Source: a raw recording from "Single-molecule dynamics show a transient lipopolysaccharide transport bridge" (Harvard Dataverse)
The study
The authors film bacteria (inferred to be live Escherichia coli) by single-molecule TIRF, which lights only the side of each cell next to the coverslip. In each recording one subunit of the LPS transport machine (LptA, B, C, D or E) is dye-labelled. These proteins carry LPS from the inner to the outer membrane. Other recordings in the collection use arabinose induction or LpxC inhibition.

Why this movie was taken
It is one of many recordings for tracking single molecules of each subunit. Here LptB, the cytoplasmic ATPase of the inner-membrane complex, is labelled (yellow to white; tag and dye unknown) in untreated cells, with no recorded stimulus. Blue cell bodies come from one inverted phase-contrast still taken about 42 s earlier, repeated in every frame and possibly slightly offset. The movie is the first 150 of 600 frames, 0.10 s apart (0 to 15.2 s): a spot-rich 30.7 µm square, 0.080 µm per pixel after 2x enlargement, lightly smoothed, background-subtracted, fixed contrast, no bleach or drift correction. Spots are diffraction-limited; they may vanish by bleaching, blinking or leaving the lit zone, and some may be dye on the glass.

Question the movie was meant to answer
How do individual LptB molecules behave over time in untreated cells?

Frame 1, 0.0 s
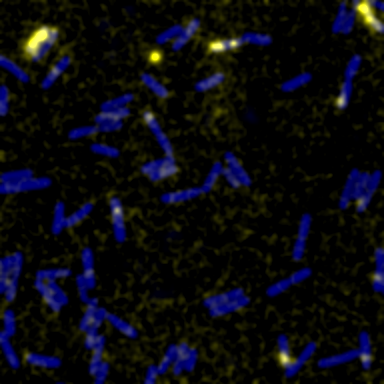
These rod-shaped bacteria, probably *E. coli*, keep an outer membrane whose outer leaflet is mostly LPS, and LPS made at the inner membrane has to cross the periplasm to reach it. From other work, a dimer of LptB in the cytoplasm clamps beneath LptF and LptG and hydrolyses ATP. That drives LPS out of the inner membrane onto LptC, along an LptA bridge and through LptD/E to the cell surface. The labelled LptB therefore reports on the motor end. A complex tied into a bridge should be held nearly still, an unbridged one should drift in the inner membrane, and free cytosolic LptB would probably move too fast to form a sharp spot in 0.1 s. Tracking can probe which of these states molecules occupy, and for how long.

At the start, the untreated cells carry LptB very unevenly. Many rods show only faint, diffuse signal, while a few hold a distinct focus, such as the long cell near the centre with one at its pole. Several cells are far brighter, with overlapping signal that must come from many fluorophores, perhaps from higher labelling or damaged cells. The bright isolated spot outside any cell is probably dye on the glass. One frame cannot yet separate bound from mobile LptB.

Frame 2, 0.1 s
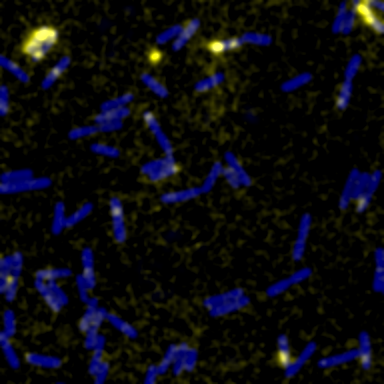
LptB already appears to show more than one kind of behaviour, though a single 0.1 s step cannot establish it. The focus at the pole of the long central cell stays in place, as do those in a few other rods, which is what LptB held in a slow or bridged complex would do. A slowly drifting inner-membrane complex would look much the same over so short a time: at a typical membrane-protein diffusion of about 0.1 µm²/s, it would move only about 0.2 µm.

In the clump at the foot of that cell, by contrast, a diffuse patch gives way to a compact focus at the clump's edge. A molecule may have slowed there or entered the lit zone, but noise or blinking could do the same. In the very bright cell near the corner, the signal spreads into a broader, patchier shape, probably because many mobile fluorophores rearranged or a loosely attached cell shifted. The off-cell spot hardly moves, arguing against stage drift as the cause.

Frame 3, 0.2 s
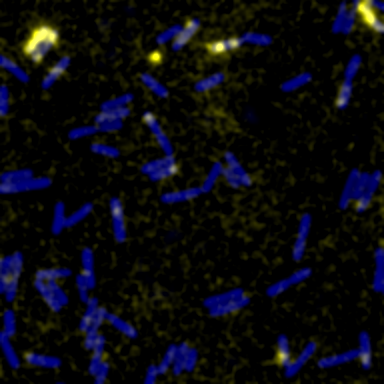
LptB again divides into slow and faster-changing populations. The focus at the edge of the clump below the long central cell persists into a second frame, which makes a one-frame noise peak less likely. It shifts inward by roughly 0.2 µm, small enough for localisation error or slow inner-membrane diffusion, so it is not yet evidence of a bridged complex. The polar focus in the long cell stays within about 0.1 µm, still compatible with either a bridge-held or a slowly drifting complex.

In the bright cell just beyond the off-cell spot, the intense polar patch breaks into a compact focus with a dimmer extension toward the tip, while a second focus further along the cell remains. Several labelled molecules probably share that pole and some are moving, though blinking could also redistribute the light. A focus in the cluster at the left edge fades to diffuse signal, through bleaching, blinking, faster motion or leaving the lit zone.

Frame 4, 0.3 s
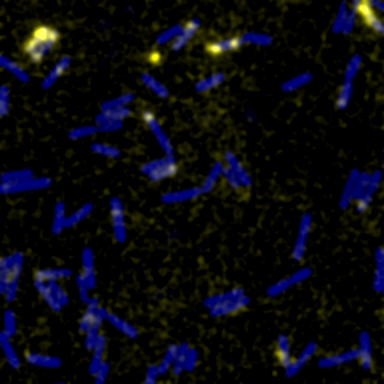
LptB in the bright cell beyond the off-cell spot shows two behaviours side by side. The focus further along the cell stays put, while the brightest polar signal shifts about 0.3 to 0.4 µm toward the tip, into the dim extension seen a moment ago. For an unbridged complex that would be an unusually long step in 0.1 s, because inner-membrane proteins in *E. coli* mostly diffuse at 0.01 to 0.1 µm²/s (PMC3485324), or typically 0.2 µm at most. One fluorophore dimming as a neighbour brightened explains it at least as well, so this need not be a single molecule's path.

In the clump below the long central cell, the edge focus moves only another 0.1 µm or so, again inward. That is close to localisation error, so slow drift and confined jitter cannot yet be separated. Diffuse signal now spreads from it along the adjoining rod, perhaps from faster LptB blurred during the exposure, or only fluctuating background. The long cell's polar focus holds its place, but three steps are still too few to show bridge attachment.

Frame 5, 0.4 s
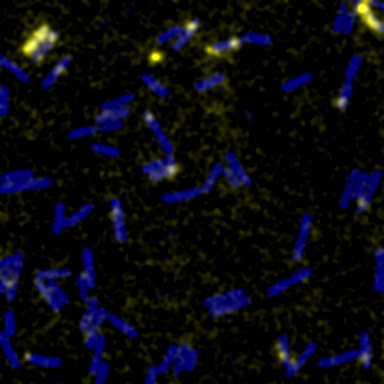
LptB at the pole of the bright cell beyond the off-cell spot loses much of its signal within one exposure, while the second focus in that cell holds its position and most of its brightness. So abrupt a drop suggests that one or more of several fluorophores bleached or blinked, or that LptB moved around the curved pole out of the lit zone. The weaker remainder lies about 0.4 µm farther toward the tip, so the earlier outward shift may partly reflect this changing mixture rather than one complex travelling.

In the pair of rods above the off-cell spot, LptB that had been diffuse along one rod is now a bright focus near its outer pole, built up over three exposures. A molecule that slowed there would do this, as would recovery from a dark state.

In the clump below the long central cell, the edge focus brightens without clearly moving, favouring slow or confined LptB; a second molecule overlapping it, or blinking, could explain the gain. The long cell's polar focus also stays put, though dimmer. In the very bright corner cell, the compact patch gives way to streaks along the cell's length, so many fluorophores are still redistributing or the cell is shifting.

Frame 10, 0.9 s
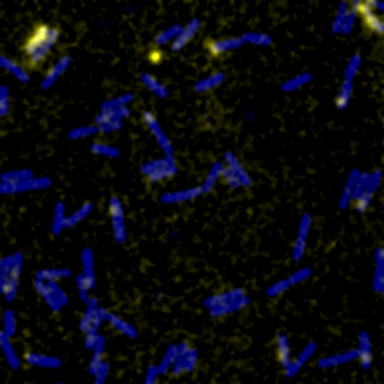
Two LptB foci drop out here, while others persist. In the clump below the long central cell, the edge focus stays bright to 0.5 s while creeping inward, about 0.4 µm in all since 0.1 s. It weakens at 0.6 to 0.7 s, when it sits about 0.3 µm away along the rod's edge, and leaves only a faint, broad trace by 0.9 s. A small net drift in one direction fits a slow complex in the inner membrane better than one pinned by a bridge. The fading could mean that one of two labelled copies went dark, perhaps in one complex since LptB works as a dimer, but two overlapping complexes, faster motion or a gradual exit from the lit zone would also fit.

In the bright cell beyond the off-cell spot, the second focus holds its position to 0.7 s and is gone at 0.8 s, an abrupt loss without visible travel that favours bleaching or blinking over diffusion. That cell's polar signal brightens again at 0.7 s, so its earlier drop was not simply permanent bleaching.

The long cell's polar focus remains in place for nearly a second, strengthening the case for confinement, though the curved pole itself can restrict apparent movement.

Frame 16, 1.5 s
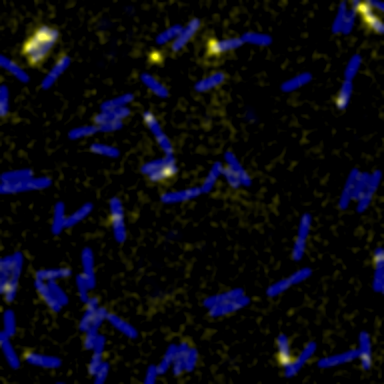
LptB returns to the clump's edge below the long central cell. A moderate focus near the same place at 1.1 s is nearly lost at 1.2 s, then returns and becomes a strong, nearly stationary focus at 1.4 to 1.5 s. One fluorophore that blinked is possible, and so is a different LptB arriving at the same spot. Repeated occupation would fit a site where complexes linger, but two visits cannot show a bridge.

In the left arm of the V-shaped pair near the lower edge, LptB signal shifts by roughly 0.4 µm toward the junction and brightens, most of it between 1.3 and 1.5 s. An unbridged complex drifting in the inner membrane could do this, although the signal is broad and several molecules may contribute.

The focus in the cluster at the right edge holds to 1.1 s, is weak and displaced at 1.2 s, then is lost, favouring bleaching, blinking or a short move out of view. The long cell's polar focus persists, extending its confinement to 1.5 s.

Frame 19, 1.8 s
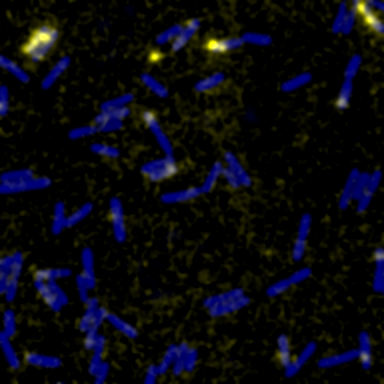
LptB at the clump's edge below the long central cell now wavers. The focus stays put but dims at 1.6 s, then shifts about 0.3 µm toward the junction with the long cell and becomes weaker and broader by 1.8 s. That could be a complex drifting in the inner membrane and blurring during the exposure, or one fluorophore fading beside another. Either way, this weakens the case for a fixed bridge there.

In the bright cell beyond the off-cell spot, the polar signal gathers into a compact focus at 1.6 s, and a second builds about 0.8 µm inward over the next two frames. The pole still saturates the display throughout, so at least two labelled LptB populations are present rather than one molecule moving between sites.

In the left arm of the V-shaped pair, LptB spreads along the arm and dims, fitting mobile complexes that disperse, bleach or leave the lit zone. The long cell's polar focus persists, slightly more diffuse.

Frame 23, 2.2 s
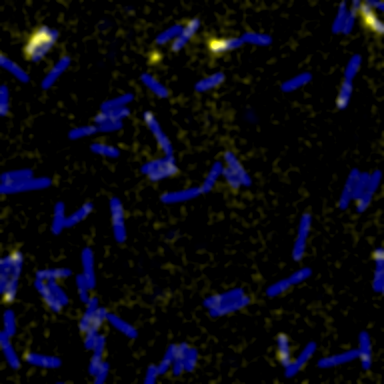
LptB at the clump's edge below the long central cell sharpens again into a compact focus at 1.9 to 2.0 s, then fades to diffuse signal by 2.2 s. The fading comes with little travel, which fits blinking, bleaching or exchange at a slow site better than steady drift away.

In the pair above the off-cell spot, LptB is again concentrated near one rod's outer pole, strongest at 1.9 to 2.0 s and fading by 2.2 s. In the cluster at the left edge, two foci emerge at 2.1 s about 3 µm apart, at opposite ends, and both remain at 2.2 s. One complex could not produce both, so separate LptB molecules probably slowed, recovered from blinking or entered the lit zone.

In the bright cell beyond the off-cell spot, LptB signal fills the gap between the two foci by 2.1 s and the brightest part shifts inward. Mobile complexes may be mixing there, but the stationary off-cell spot also fluctuates, so brightness changes alone could contribute. The long cell's polar focus persists.

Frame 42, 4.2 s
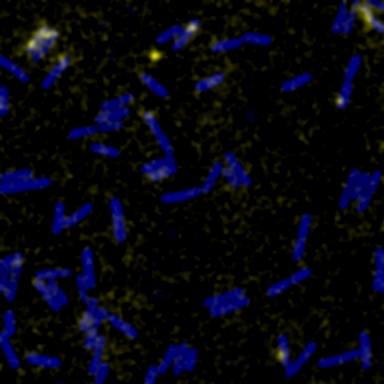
LptB signal is now being lost from cells faster than new foci replace it, most plainly in the bright cell beyond the off-cell spot. Its polar signal stays strong and splits into adjacent patches by 2.9 s, drops to a trace by 3.3 s, and is gone from 3.6 s on. Near-total loss from several fluorophores in about half a second could be bleaching of the last few, or the pole lifting out of the lit zone; the single earlier still cannot show whether the cell moved. Ordinary cells dim too, by about a third since the start, and the bright corner cells by more, probably through bleaching. The off-cell spot falls to about half its brightness at 3.9 s and recovers, without blurring, so focus was not lost, although a brief change in illumination could add to the dip.

Elsewhere, LptB returns to one pole of a rod in the pair above the off-cell spot from 3.2 s and to another rod's pole by 3.9 s; both remain at 4.2 s, suggesting recovery from blinking or newly arrived molecules. The focus at the lower pole of the right-hand two-cell chain has held its place since the movie began, fitting confined LptB, while the long cell's polar focus weakens without leaving.

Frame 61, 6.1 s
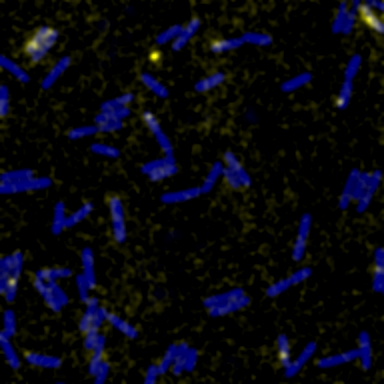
LptB now falls into long-lived, confined foci and brief visits elsewhere. At the lower pole of the right-hand two-cell chain, LptB has stayed within about 0.1 µm for the full 6 s, far longer than free membrane diffusion would normally allow. A second patch appears about 1.3 µm inward from 5.1 s, shifts slightly and is lost by 6.0 s while the polar focus remains, so another LptB probably passed or blinked there. The long cell's polar focus also persists and regains brightness, so its earlier weakening was not steady bleaching. Both could be bridge-held complexes, but poles can also trap LptB or receive successive molecules.

LptB also returns abruptly to the pole of the bright cell beyond the off-cell spot, as a strong focus at 5.3 s after more than a second dark, and the pole stays labelled afterwards. So the loss at 3.6 s was not permanent bleaching of everything there. Shorter visits continue: the polar focus in the pair above the off-cell spot is lost by 4.5 s, while LptB emerges in the left-edge cluster at 6.0 s. Signal in ordinary cells has levelled off, so replacement now roughly balances loss. In the V's left arm, LptB spreads along the arm, then gathers again, fitting several mobile or blinking molecules.

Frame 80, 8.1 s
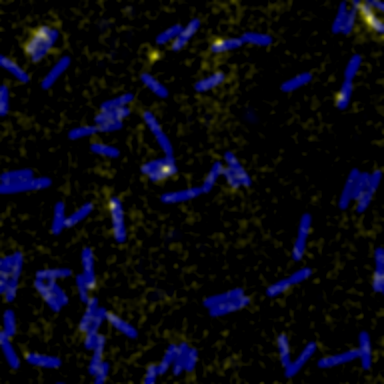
LptB in the clump below the long central cell now behaves as a slow but mobile molecule. Signal flickers at the clump's edge at 6.7 s, lapses, and is re-established from 7.1 s. It sharpens there until 7.4 s, then moves about 0.6 µm inward by 8.1 s while remaining compact. If this is one molecule, the shift fits an unbridged complex drifting slowly in the inner membrane better than a fixed bridge, though exchange between neighbouring molecules remains possible.

The long cell's polar focus is lost within one exposure, between 6.5 and 6.6 s, without visible travel and does not return, so bleaching or a long dark state probably ended the observation. At the lower pole of the right-hand chain, LptB shifts toward the tip over its last few frames, goes dark at 7.5 s after more than 7 s in place, and reappears 0.5 to 0.8 µm inward at 8.1 s, weakening the case for one bridge-held complex. The bright cell's LptB by contrast stays within about 0.1 µm from 6.2 s.

LptB in the V's left arm resolves into two foci at 6.7 to 7.1 s, confirming several labelled molecules, before both disappear. A polar focus emerges again in the rod below and left of the clump, which had also carried one at the start.

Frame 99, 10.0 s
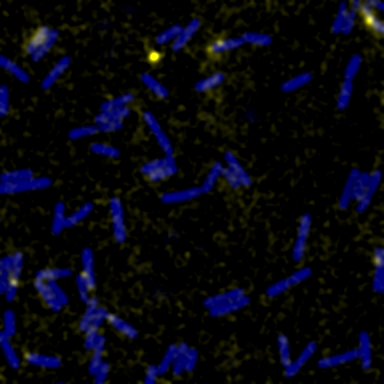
Mobile LptB and brief visits dominate this interval. In the clump below the long central cell, LptB blurs at 8.4 s, returns by 8.7 s about 0.4 µm nearer that cell's foot, stays compact as it slips back inward by about 0.3 µm to 9.2 s, then loses most of its signal in one exposure at 9.3 s. One complex drifting slowly in the inner membrane and then bleaching or blinking fits this, but a second molecule appearing after the gap would look similar.

In the rod below and left of the clump, the polar focus spreads inward from 8.7 s and is lost by 9.2 s, as expected if LptB left the pole by diffusion, though bleaching may have finished it. At the lower pole of the right-hand chain, LptB brightens into two adjacent patches at 8.9 to 9.0 s, then only a weak trace returns. Several molecules probably sustained that site, further weakening the single-bridge reading.

LptB settles at the pole of the rod beside the lower-left chain from 9.1 s and at two sites in the chain itself from 9.2 s, while the bright cell's focus still holds its place. The brightening off-cell spot shows that intensity alone cannot report recruitment.

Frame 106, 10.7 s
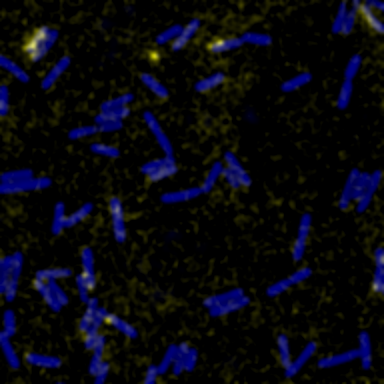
LptB stays at several sites while its brightness swings, so fluorophore behaviour or exchange, and not movement alone, shapes these traces. At the pole of the rod beside the lower-left chain, the focus dims from 10.2 s, brightens at 10.5 s, weakens again, then is bright at 10.7 s in nearly the same place, without ever fully disappearing. One slow LptB whose light fluctuates fits best, though brief overlap of two molecules at a favoured pole would look alike. The chain's two foci hold position to within localisation error, supporting confinement there.

In the rod below and left of the clump, LptB returns near the upper pole at 10.2 to 10.4 s, then spreads along the cell, as expected of mobile inner-membrane complexes. The left-edge focus is lost by 10.2 s without visible travel.

In the bright cell beyond the off-cell spot, a second polar patch joins the steady focus, about 0.7 µm closer to the tip, so at least two labelled LptB molecules share that pole. The off-cell spot's sudden dimming shows that fluorophore behaviour alone can mimic departure.

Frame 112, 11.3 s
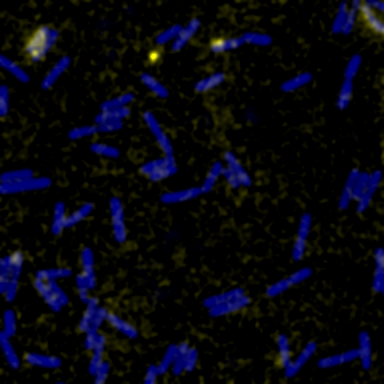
LptB turns over across many cells in this interval: most of the recent slow foci go dark while a new one settles elsewhere. At the pole of the rod beside the lower-left chain, the focus keeps its position through another dim-and-bright cycle, then weakens at 11.2 s and leaves only a diffuse trace at 11.3 s. It has occupied one small area for about 2 s and never visibly travelled, so a dark state or bleaching explains this dropout better than diffusion away, and one frame cannot tell which. The neighbouring chain's two foci also fade in place.

In the rod below and left of the clump, LptB gathers again near the upper pole and is sharpest at 10.9 s, then spreads along the cell and disappears, as mobile inner-membrane complexes might. In the left-edge cluster, LptB becomes distinct at one rod's pole at 11.0 s and stays there, broadening by 11.3 s; a molecule may have slowed there or recovered from blinking.

The bright cell's adjacent polar patches give way to one compact focus, the steady one, as the tipward patch is lost, showing unequal blinking, bleaching or redistribution among several fluorophores.

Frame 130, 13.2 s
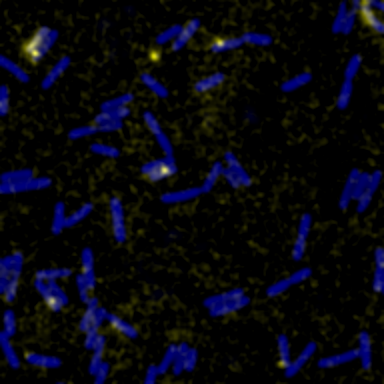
LptB settles again in the clump below the long central cell. Only diffuse or flickering signal is present there until 12.4 s. A focus then emerges at 12.5 s on the side nearest that cell's foot, moves about 0.3 µm inward within 0.1 to 0.2 s as it brightens, and creeps slightly farther by 13.2 s. The total of about 0.4 µm in 0.7 s is no slower than expected of an unbridged inner-membrane protein, so it does not argue for a bridge. Repeated visits to this region more likely reflect exchange or blinking than one permanent bridge.

LptB also brightens in place in the rod of the bent group to the clump's lower left, dims at 12.9 s and recovers, as a slow molecule with fluctuating light would. At the pole of the rod beside the lower-left chain, LptB is back and creeps about half a micrometre along the rod while staying compact, so this one is slow rather than fixed. At the upper outer pole of the cluster above the clump, it shows only at 11.8 to 12.4 s. In the V's left arm, LptB reappears near the foot, spreads along the arm and gathers there again, favouring local mobility.

The bright cell's polar focus persists but dims, still within a small area.

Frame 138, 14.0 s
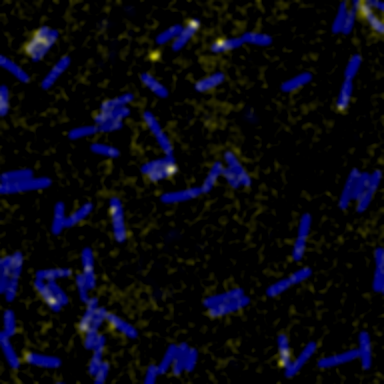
LptB in the clump below the long central cell is still moving within a small area. The focus dims at 13.3 s, recovers at 13.4 s almost 0.4 µm nearer that cell's foot, slips back inward by 13.7 s, and ends about 0.5 µm from its 13.2 s position, toward the foot. One complex wandering within a limited stretch of inner membrane would fit, as would alternating neighbouring molecules; a rigid bridge fits less well. Confinement alone need not mean bridging, because the inner-membrane protein TonB roams freely within regions about 0.27 µm in radius (PMC5147803).

LptB also appears at the pole of a rod in the pair above the off-cell spot from 13.4 s and stays there, and returns weakly to the lower pole of the right-hand chain from 13.6 s. Such reuse of poles fits blinking, exchange or local trapping. In the V's left arm, LptB peaks near the foot at 13.6 to 13.7 s, then occupies two spots along the arm by 14.0 s, again suggesting several molecules.

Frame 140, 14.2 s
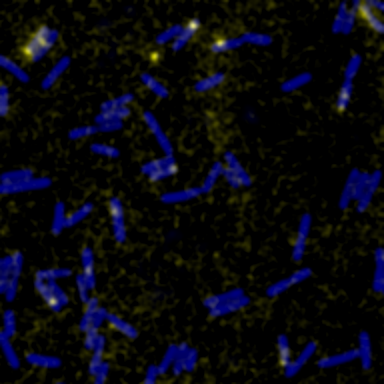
LptB in the clump below the long central cell loses roughly a third to a half of its signal over 0.2 s while staying within about 0.2 µm of the same place, next to that cell's foot. The wandering described at 14.0 s has slowed. Dimming with so little travel fits blinking, or loss of one of two or more labelled copies, better than drift away, although partial movement out of the lit zone remains possible.

At the lower pole of the right-hand chain, a second LptB patch appears about 1 µm inward at 14.1 s and remains at 14.2 s, while the polar signal stays. One complex could not account for both, so at least two labelled molecules now share that cell, as they seemed to at 5.5 s.

The polar focus in the pair above the off-cell spot holds position, as does the focus in the bent group at lower left, both fitting slow or confined LptB.

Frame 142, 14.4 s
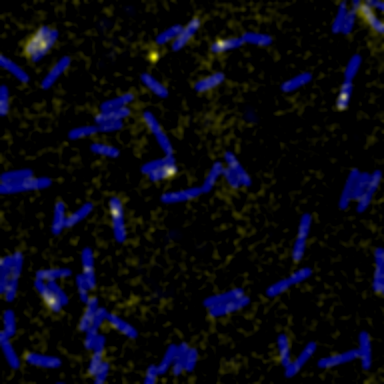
LptB in the clump below the long central cell recovers rather than leaves. Its focus regains brightness in place beside that cell's foot at 14.3 s, then shifts about 0.3 µm inward at 14.4 s. The dimming I noted at 14.2 s was therefore reversible, which argues against bleaching of one of two labelled copies and favours blinking, brief blurring or a second molecule. The renewed shift fits slow, local movement in the inner membrane better than a rigid bridge.

In the pair above the off-cell spot, the polar focus is lost within one 0.1 s step without visible travel, so bleaching or a dark state probably ended a visit of nearly 1 s. At the lower pole of the right-hand chain, LptB merges into one broad patch, then the inner focus dominates over a weaker polar trace, fitting mobile or blinking molecules close together. LptB also sharpens near the upper pole of the rod below and left of the clump, while it fades from the V's left arm.

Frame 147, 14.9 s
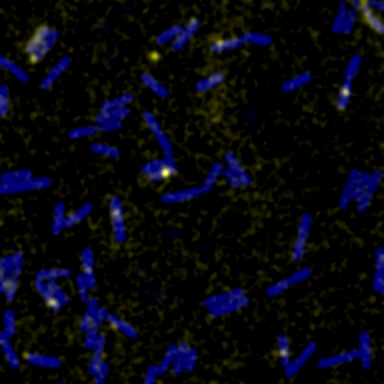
LptB in the clump below the long central cell alternates between sharp and blurred phases while staying local. Its focus is compact at 14.5 s and dim and spread at 14.6 s. It recovers at 14.7 s and is bright and nearly still at 14.8 to 14.9 s, about 0.4 µm inward of its 14.4 s position. One inner-membrane complex that moved briefly, smearing its light during the exposure, and then slowed would fit. Blinking followed by a neighbouring LptB lighting up would look similar, and 0.1 to 0.2 s of stillness is too short to show bridging.

In the right-hand chain, the inner LptB focus brightens and shifts roughly 0.4 µm farther from the pole as the polar signal fades to a trace, so local drift or unequal blinking now favours the inner site.

LptB regathers partway along the V's left arm by 14.8 s, so its fading at 14.4 s was temporary. The bent group's focus dims at 14.5 s and returns in place, consistent with blinking of slow LptB.

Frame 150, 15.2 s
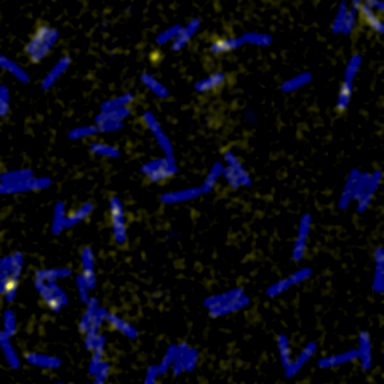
LptB in the clump below the long central cell ends its latest bright phase just as a new slow focus forms elsewhere. The clump focus dims and stretches by 15.0 s, leaves a weak streak at 15.1 s and only diffuse signal at 15.2 s. Its light spreads without a clear path, so a complex moving faster in the inner membrane could explain this, as could bleaching or blinking. Earlier recoveries at this site mean the loss may be temporary.

In the left-edge cluster, LptB gathers into a focus at 15.0 s and brightens through 15.2 s within about 0.1 µm, as a slowed or recovering molecule would, perhaps joined by another. The V's left-arm focus disappears in one step. The inner focus in the right-hand chain dims, but both its sites remain occupied.

Over these 15 s, LptB shows slow phases, local drift and repeated reappearance, but no focus alone proves bridge attachment; dark states and exchange keep its true residence time uncertain.

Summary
LptB is the ATPase that, in other work, powers LPS extraction from the inner membrane into the LptA bridge leading to the outer membrane. A bridged complex should be nearly still, an unbridged one should drift in the membrane, and free cytosolic LptB should blur.

LptB was slow or confined in some places. It stayed at the long central cell's pole until 6.5 s, at the lower pole of the right-hand chain until 7.4 s, and near one pole of the bright cell beyond the off-cell spot from 6.2 s to the end, there probably as several molecules. The bent group's focus also held its place from about 12.4 to 15.2 s.

Elsewhere LptB moved or changed over. In the clump below the long cell its focus shifted about 0.6 µm by 8.1 s, then wandered, blurred and recovered from 12.5 to 15.2 s. At the pole of the rod beside the lower-left chain it crept about half a micrometre from 11.6 to 13.2 s. In the V's left arm it spread and regathered repeatedly until its loss at 15.0 s.

The brightest cells dimmed overall and ordinary cells lost about a third of their signal in the first 4 s, probably through bleaching. Ordinary cells then stayed level as new foci kept appearing, including in the left-edge cluster at 15.2 s.

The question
This movie answers the question partly. Individual LptB foci showed slow phases lasting from tenths of a second to seconds, shifts of roughly 0.3 to 0.6 µm, and abrupt losses often followed by reappearance. The foci at the long cell's pole (0.0 to 6.5 s), the right-hand chain's pole (0.0 to 7.4 s) and the bright cell (6.2 to 15.2 s) best show confinement: their mean squared displacement stayed near 0.01 µm² or less for lags up to 0.8 s, about what a faint stationary spot gives. The clump best shows local mobility: from 12.5 to 14.9 s it rose from 0.03 to about 0.16 µm² and levelled off, as for diffusion near 0.1 µm²/s within a region a few tenths of a micrometre across. Two other untreated LptB recordings, tracked the same way, held relatively more mobile foci, so this movie's share of still ones may not be typical.

Two limits remain. Blinking, bleaching and exchange hide true residence times, and overlapping molecules prevent secure single tracks in bright cells. Nothing here reports LptA or LptD, and unbridged inner-membrane proteins can be confined too (TonB, PMC5147803), so stillness cannot be equated with bridging.

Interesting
1. LptB reused particular sites. The left-edge cluster held foci within about 0.7 µm of each other at 0.9, 6.1 and 15.2 s. The pole in the pair above the off-cell spot filled at about 0.4, 2.0, 3.6, 9.4 and 13.8 s, and the bright cell's pole emptied at 3.6 s and refilled at 5.3 s. Favoured transport sites, polar trapping or blinking could explain this (low to moderate confidence). Compare reuse with simulated membrane diffusion, fixed cells and an unrelated inner-membrane protein.

2. LptB in the clump alternated between compact and blurred phases from 14.4 to 15.2 s. One complex may switch between held and mobile states, although exchange fits too (low confidence). Use sparser labelling and faster exposures, then test whether LptA depletion or ATPase-dead LptB changes the switching.

3. LptB signal differed greatly between cells: a few were intensely bright at 0.0 s while most were nearly dark. The difference is clear, but unequal expression, labelling or cell damage could cause it. Combine a viability stain, an unlabelled-strain dye control and LptB quantification per cell.

